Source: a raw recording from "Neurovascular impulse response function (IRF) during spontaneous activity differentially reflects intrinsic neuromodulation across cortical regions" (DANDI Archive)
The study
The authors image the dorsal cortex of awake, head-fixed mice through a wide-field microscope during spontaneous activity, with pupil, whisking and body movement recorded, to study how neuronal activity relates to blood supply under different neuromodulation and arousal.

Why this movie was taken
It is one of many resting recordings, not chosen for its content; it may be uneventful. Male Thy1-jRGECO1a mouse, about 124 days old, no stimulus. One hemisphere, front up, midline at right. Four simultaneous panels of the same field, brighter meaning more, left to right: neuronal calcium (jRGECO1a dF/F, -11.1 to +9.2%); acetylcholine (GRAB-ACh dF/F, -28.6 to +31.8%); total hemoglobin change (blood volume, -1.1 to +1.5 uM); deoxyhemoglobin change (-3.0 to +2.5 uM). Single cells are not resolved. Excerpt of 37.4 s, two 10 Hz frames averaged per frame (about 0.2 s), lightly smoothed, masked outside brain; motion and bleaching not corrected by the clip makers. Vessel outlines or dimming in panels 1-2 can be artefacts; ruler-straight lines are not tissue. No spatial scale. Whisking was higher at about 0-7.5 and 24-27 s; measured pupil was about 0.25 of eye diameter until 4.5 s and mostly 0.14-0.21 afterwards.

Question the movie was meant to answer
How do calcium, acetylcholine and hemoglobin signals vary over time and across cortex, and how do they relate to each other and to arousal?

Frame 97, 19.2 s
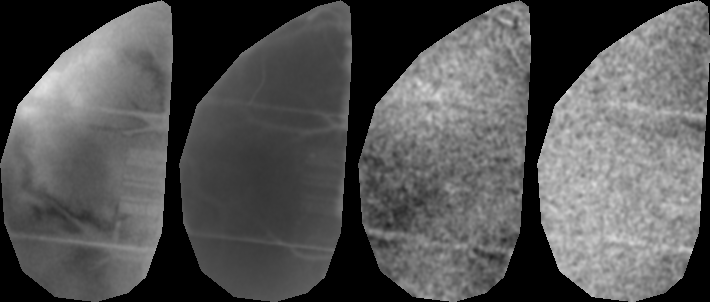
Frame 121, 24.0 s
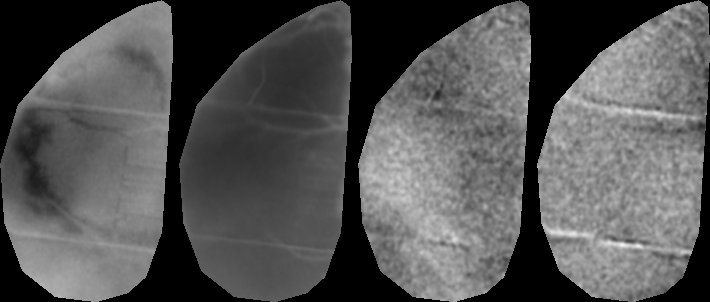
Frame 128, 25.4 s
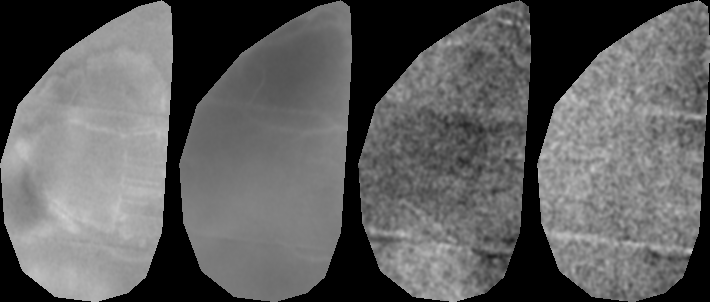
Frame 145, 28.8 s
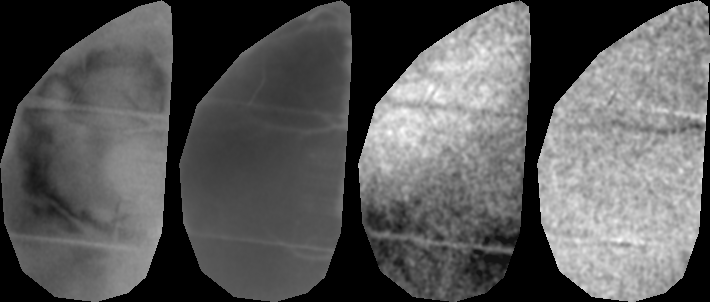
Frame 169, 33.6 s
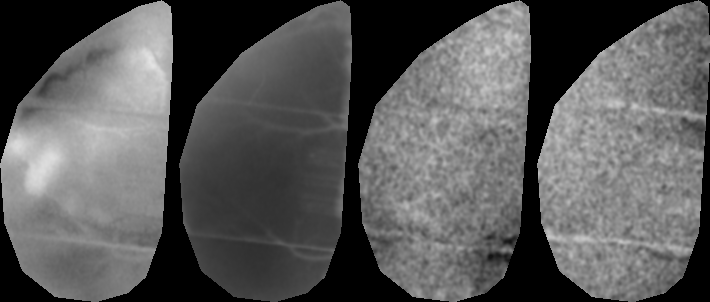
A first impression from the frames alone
Sub-second acetylcholine pulses change their region of maximum from event to event. Seen: GRAB-ACh rises within a second near 17.2 and 23.6 s, most posterolaterally (about 12-13% against 2-3% frontolaterally). Near 31.4 s the order reverses, with frontal cortex gaining 6-7% and posterior cortex under 2%. Total hemoglobin changes little each time. Established: basal forebrain cholinergic neurons project topographically, but widefield work stresses a dominant cortex-wide signal tied to movement and pupil. Inference: small groups of cholinergic neurons may be recruited separately during quiet, possibly drowsy, periods. Fixed sensor expression or illumination cannot reverse the ranking of regions, although local absorption at the GRAB wavelengths might add to it. Only three or four events are available.

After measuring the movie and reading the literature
Acetylcholine pulses hit different cortical regions each time
In one mouse recording, three brief rises of an acetylcholine sensor without extra whisking were strongest at the back of the cortex twice and at the front once, so these signals cannot be one fixed cortex-wide pattern, although their source is untested.

What cannot be tested here comes first: there is no ligand-insensitive sensor, cholinergic-axon imaging, off-peak fluorescence channel or EEG, so cause and sleep state remain inference.

What is seen: as whisking and pupil size fall, the acetylcholine sensor declines and then jumps four times in the main movie. Two of four jumps, at 17.4 and 23.7 s, are largest posteriorly (9-11% against -0.4 to 5.5% frontally). One, at 31.4 s, is largest frontally (8-9% against 1-2.5%). One, at 25.2 s, missed by the first reader, covers the hemisphere at 12-18% and comes with whisking. The posterior maps correlate at 0.96 with each other and -0.90 with the frontal map. The observation is confirmed.

One fixed map plus quiet-frame noise did not reproduce this in any of 5,000 surrogates, so expression or illumination alone is excluded. Total hemoglobin changes at the regional jumps are worth roughly 0.1-0.5% of fluorescence; deoxyhemoglobin falls 1 uM at 31.4 s, but evenly. Acetylcholine and blood-volume maps do match at one event (0.87) and oppose at another (-0.72). The order still reverses after a permissive hemoglobin regression. No image shift was found. Frame averaging, smoothing and per-pixel baselines cannot swap front and back; excerpting can bias frequency; the authors' own hemoglobin correction could not be checked.

The change of map repeats in two of five other movies (rec_16124030, same mouse; rec_16124009, another mouse), is marginal in rec_16123982, where all 14 events peak frontally, and is absent in rec_16124031 and rec_16123995: three of six movies overall. The global component still carries 95-99% of variance.

Two attractive extensions did not hold. Front and back half-rise times differ by less than one frame, without consistent order elsewhere, so spread from a starting region is not shown. Deviating events are 8 of 13 at low whisking against 8 of 23 otherwise (p=0.17); the correlation with whisking weakens to -0.36 (p=0.050) after controlling amplitude and movie. Fast-calcium size predicted nothing.

The best reading is regional phasic release on a dominant global signal. Topographic basal forebrain groups are a plausible source from known anatomy (abstracts), but regional clearance or local cholinergic cells are not excluded.

The record does not report this and the paper was not found. The nearest paper opened, Collins 2023, already shows global plus heterogeneous cholinergic axon activity; Lohani 2022 could not be opened and may hold similar maps. What remains new is full-field maps of single spontaneous pulses that swap front and back.

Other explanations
(a) One global signal times a fixed expression/illumination map: cannot reverse ranks; rejected in 3 of 6 movies, sufficient in 2 of 6, marginal in 1. <2% for the main movie. 
(b) Hemoglobin absorption or over-correction: Beer-Lambert estimate (extinction values from memory, 0.5-1 mm each way) gives 0.1-0.5% dF/F for the changes seen, 2.4% at most for 1+1 uM. The reversal survives a permissive Hb regression (17.4 s front 3.2, back 9.1; 31.4 s front 6.7, back -0.9%). Against this: ACh and HbT step maps correlate 0.87 at 23.7 s and -0.72 at 25.2 s, but the sign is not fixed and the HbT steps are small. ~5%. 
(c) Motion or focus: no shift, smooth maps, seconds-long decay. ~4%. 
(d) Calcium crosstalk: step-map correlations -0.45, -0.69, +0.59, -0.43. ~3%. 
(e) Regional clearance, receptor kinetics, or cortical ChAT/VIP cells instead of basal forebrain subgroups: not separable here, ~15-20%. 
(f) Saturation: levels before events 1, 2, 4 are about -14 to -27%, far below the +30% seen earlier; rejected. 
(g) Display or processing: averaging two 10 Hz frames blurs onset by up to 0.2 s and 1-px smoothing blurs edges; neither can swap front and back. A fixed per-pixel baseline only rescales each pixel. The projection is single-plane wide-field, mixing depths. Excerpting (37 s from the half of the run with most pupil change) cannot create the maps but can bias how often they occur. The authors' hemoglobin correction is the one processing step not checkable.

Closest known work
Nearest opened: Collins et al. 2023 (PMC10238096, passages read). Same: a dominant global cholinergic state signal over dorsal cortex plus a heterogeneous subpopulation independent of state. Differs: sparse axon segments, no full-field maps of single pulses; it warns that apparent decorrelation can be a measurement limit. Left as new: maps of single spontaneous sensor pulses whose front/back order reverses.
Lohani et al. 2022 (PMC10661869): could not be opened. Known here only by its title ('Spatiotemporally heterogeneous coordination of cholinergic and neocortical activity') and Collins' citation: heterogeneity tied to increased movement. It may already show such maps.
Chambers et al. 2026 preprint (PMC13251989, partly opened): photometry GRAB-ACh, spontaneous twitch/whisk-linked ACh larger in prefrontal than auditory cortex, absent in GFP controls; regional dissociation is sound-evoked.
PMC11177117 (passages read): closely matching sensors and channels; spontaneous M2 ACh trace correlated with calcium; no map reversal in the passages read.
Abstracts only: PMC8654357 (rostral v caudal cholinergic neurons differ); PMC4837153, PMC5890115, PMC7758062 (topographic projections).

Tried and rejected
Local start then spread: weak precursors of 0.2-0.4 s are visible in the main movie, but half-rise differences there are under one frame and in the other movies mostly within 0.1 s with no consistent order; claim dropped. Whisking link: Fisher p=0.17, partial -0.36, p=0.050; reduced to a hint. ACh level before the event: rho 0.69 with cosine to the gain map but -0.39, p=0.15 with residual/amplitude; not claimed. Fast-calcium size: none. Hb regression as a true correction: coefficients change sign between movies, R2 0.11-0.42; stress test only. Calcium-panel motion gave spurious shifts of 2-3 px in rec_16124030, presumably from moving activity; the ACh panel gave <=0.15 px. The -0.90 map correlation was not used alone: few events, smooth maps.

